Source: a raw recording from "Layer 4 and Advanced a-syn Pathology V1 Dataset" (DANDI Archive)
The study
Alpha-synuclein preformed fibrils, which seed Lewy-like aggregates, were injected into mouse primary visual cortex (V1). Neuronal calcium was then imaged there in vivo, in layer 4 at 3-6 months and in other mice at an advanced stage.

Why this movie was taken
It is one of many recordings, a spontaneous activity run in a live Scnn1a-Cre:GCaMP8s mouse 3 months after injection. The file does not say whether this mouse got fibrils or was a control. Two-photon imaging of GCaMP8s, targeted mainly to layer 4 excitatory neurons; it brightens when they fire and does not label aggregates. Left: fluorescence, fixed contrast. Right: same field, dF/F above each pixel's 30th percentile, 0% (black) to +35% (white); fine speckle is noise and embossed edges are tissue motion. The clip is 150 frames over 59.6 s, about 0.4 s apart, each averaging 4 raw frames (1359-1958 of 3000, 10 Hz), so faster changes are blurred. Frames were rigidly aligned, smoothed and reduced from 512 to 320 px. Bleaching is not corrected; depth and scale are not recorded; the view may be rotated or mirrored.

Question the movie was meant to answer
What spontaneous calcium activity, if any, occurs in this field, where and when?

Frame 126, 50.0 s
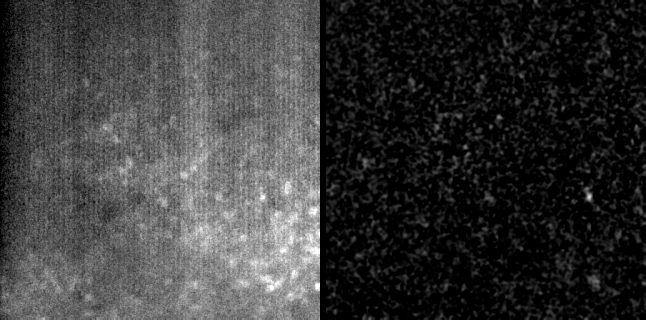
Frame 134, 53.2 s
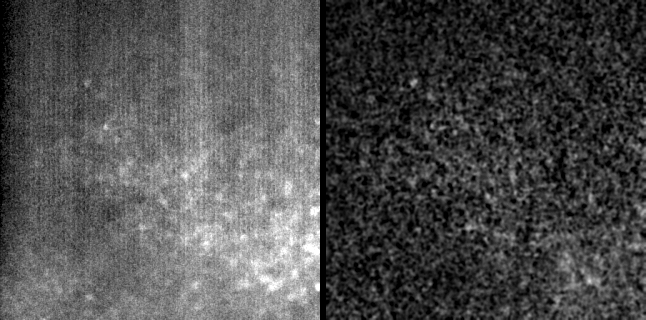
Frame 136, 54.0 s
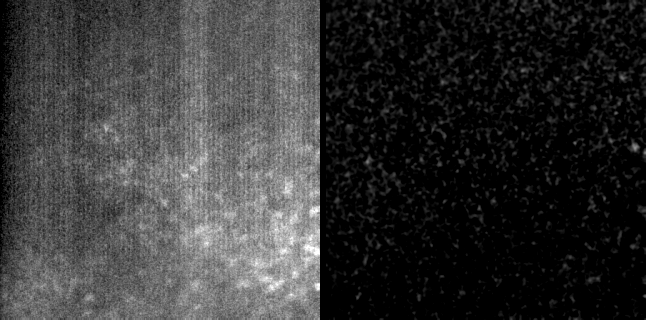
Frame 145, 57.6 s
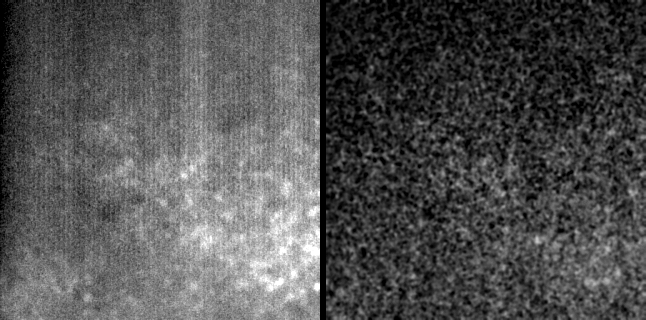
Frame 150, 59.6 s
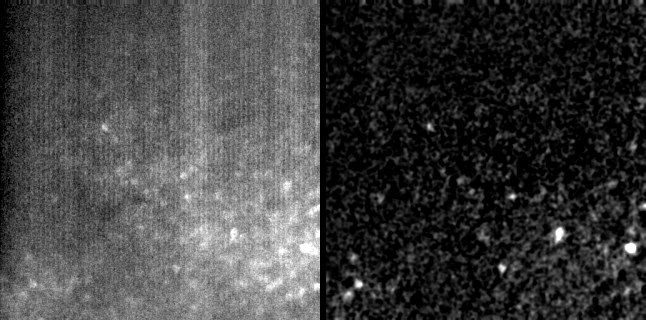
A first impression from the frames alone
Broad recruitment at the end includes dense-cluster cells that had been nearly flat. Seen in frames: at 59.6 s more compact structures are bright together than in any other sheet frame, and the two in the dense tissue are larger and more saturated than earlier events there, one with a rim and darker centre. Most of the cluster had shown little independent dF/F. Two earlier members of the sequence (from 58.4 and 58.8 s) show abrupt rises and fixed-place decays, as expected of GCaMP8s. Inference: the network may be changing state, for example with movement or arousal, showing that the bright, flat cells can respond. The frame at 58.8 s is blurred and the dense side shifts more than the rest, so tissue displacement could create some of the flares.

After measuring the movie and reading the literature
Scattered V1 cells flash together as clip ends
In the last second and a half of a quiet one-minute recording, 14 scattered spots in one mouse's visual cortex lit up one after another; they look like ordinary nerve-cell activity, similar bursts occur in all five other recordings opened, and the cause is unknown.

Limits first. The decisive tests, following these cells after raw frame 1958, a z-stack, and a behaviour record, cannot be run. The two busiest frames are among the most displaced on the dense side, with frame 150 the most displaced of all, so motion had to be excluded site by site and is not excluded everywhere.

Seen. The field is quiet, with at most three compact flares in a frame, until frames 147-150, which have 2, 2, 6 and 10. Fourteen of 38 sites are active in the last five frames, against four in any other block; shuffled timing gives at most 4 at once at the 99th percentile, 9 observed. Counts are unchanged by non-rigid registration. Frames 34, 141 and 116, displaced nearly as much, have no events. A pure shift would give 7-12% at the two large dense-side flares, which exceed 35%. Onsets are staggered: A peaks at 147 and is gone by 149, B peaks at 148 and declines, others still rise at 150. These are what calcium transients do. Against this: D and L weaken after non-rigid registration, D also rose at displaced frames 36-37, and frames 148-150 share a weak residual pattern that a small axial shift could give.

The first reader's stronger point, that bright flat cells were recruited, holds for at most 3 of 27 bright bodies, one of them motion-sensitive, while 6 of 27 had already crossed threshold earlier. Three of seven dense-side sites at the end lie on the brightest 10% of pixels, more than chance but also where motion shows most; the largest flare, C, is in a dim gap. The cluster was not silent before: 16 of 24 dense-side sites had events only before frame 147. Injected bumps of 350 raw units were found in 25 of 27 bodies, of 200 units in 9, so small responses could be missed.

Processing. Averaging four raw frames blurs onsets and can make events look more simultaneous than they were. The 60 s excerpt cuts the event off and makes it look unique. Residual rigid-alignment error may add to D and L. The 30th-percentile baseline cannot itself create compact flares (inference).

Inferred. This is the start of an ordinary spontaneous population event. All five other movies have co-active episodes above their nulls, including a cluster firing together in this mouse's other 3-month run, although here a larger share of the few sites took part (39% against 12-24%). Groups of co-active V1 cells without stimulation are described (PMC8376248). The cause, movement or arousal included, and any link to fibrils are untested. No source paper was found; nothing new is left beyond one more example.

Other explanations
(1) Lateral motion makes the flares: about 5% for A, B and C, about 30% as a contributor at D and L. Shift predicts 7-12% against 35% or more; frames 34, 141 and 116 displaced similarly give 0 events. (2) Axial shift bringing new cells into the plane: about 12%. For: residual correlation among frames 148-150 is 0.13-0.20 (99th percentile of all pairs 0.11); whole-field masked match for frame 150 is 5th lowest of 150 and for 149 lower. Against: staggered onsets and decays, match still 0.92-0.95, frames 37 and 124 with equal or worse match have 1-3 events. The decisive test (a z-stack) does not exist here. (3) Network state change with movement or arousal: perhaps 35%, compatible with the best explanation but untestable, no behaviour or pupil record. The largest brightness jump (frame 145, +13.8 grey levels) precedes A by 0.8 s, but jumps at 20, 34, 82, 122 were followed by 0-3 events per frame. (4) Bright, flat cluster bodies can respond: holds at most for 3 of 27 bodies, one of them (L) motion-sensitive, and 6 of 27 had already crossed threshold earlier, so the end adds little. Sensitivity: injected bumps of 350, 200 and 100 raw units were found in 25, 9 and 0 of 27. (5) Fibril-induced synchrony: cannot be tested, treatment not stated.

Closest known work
Nearest: PMC8376248 (opened, passages): V1 layer 2/3 neurons in awake mice co-active spontaneously, some groups seen in a single session. Same kind of event; differs in layer, indicator and absence of fibrils. PMC8643497 (opened, passages): striatal fibrils, S1 layer 2/3 at 9 months, awake; more spontaneous activity, stronger whisking response, higher correlation during whisking but not when stationary. Differs in area, layer, age, controls and recorded behaviour. PMC5030095 (opened, passages): V1 layers 2/3 and 4, locomotion effects depend on context, excitatory cells largely unresponsive in darkness. What is left as new: nothing beyond a further example in one layer 4 field.

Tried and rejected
Whole-pixel block matching (1 px or less). Non-rigid registration: counts unchanged. Negative-peak control: 0 rigid, 1 non-rigid here; 2 in rec_16238895, 0 in the other four. Circular-shift nulls in all six movies. Masked match and residual similarity for axial shift: weak positive signal. Motion and brightness as predictors. Local subpixel refit: a crescent remains at D, probably display clipping, since D is filled in the unclipped-source dF/F panel. First body test sampled single pixels (0 of 35); superseded by the mask test (3 of 27). My first claim that the flares mostly avoid bright bodies was too strong and is withdrawn after a check.

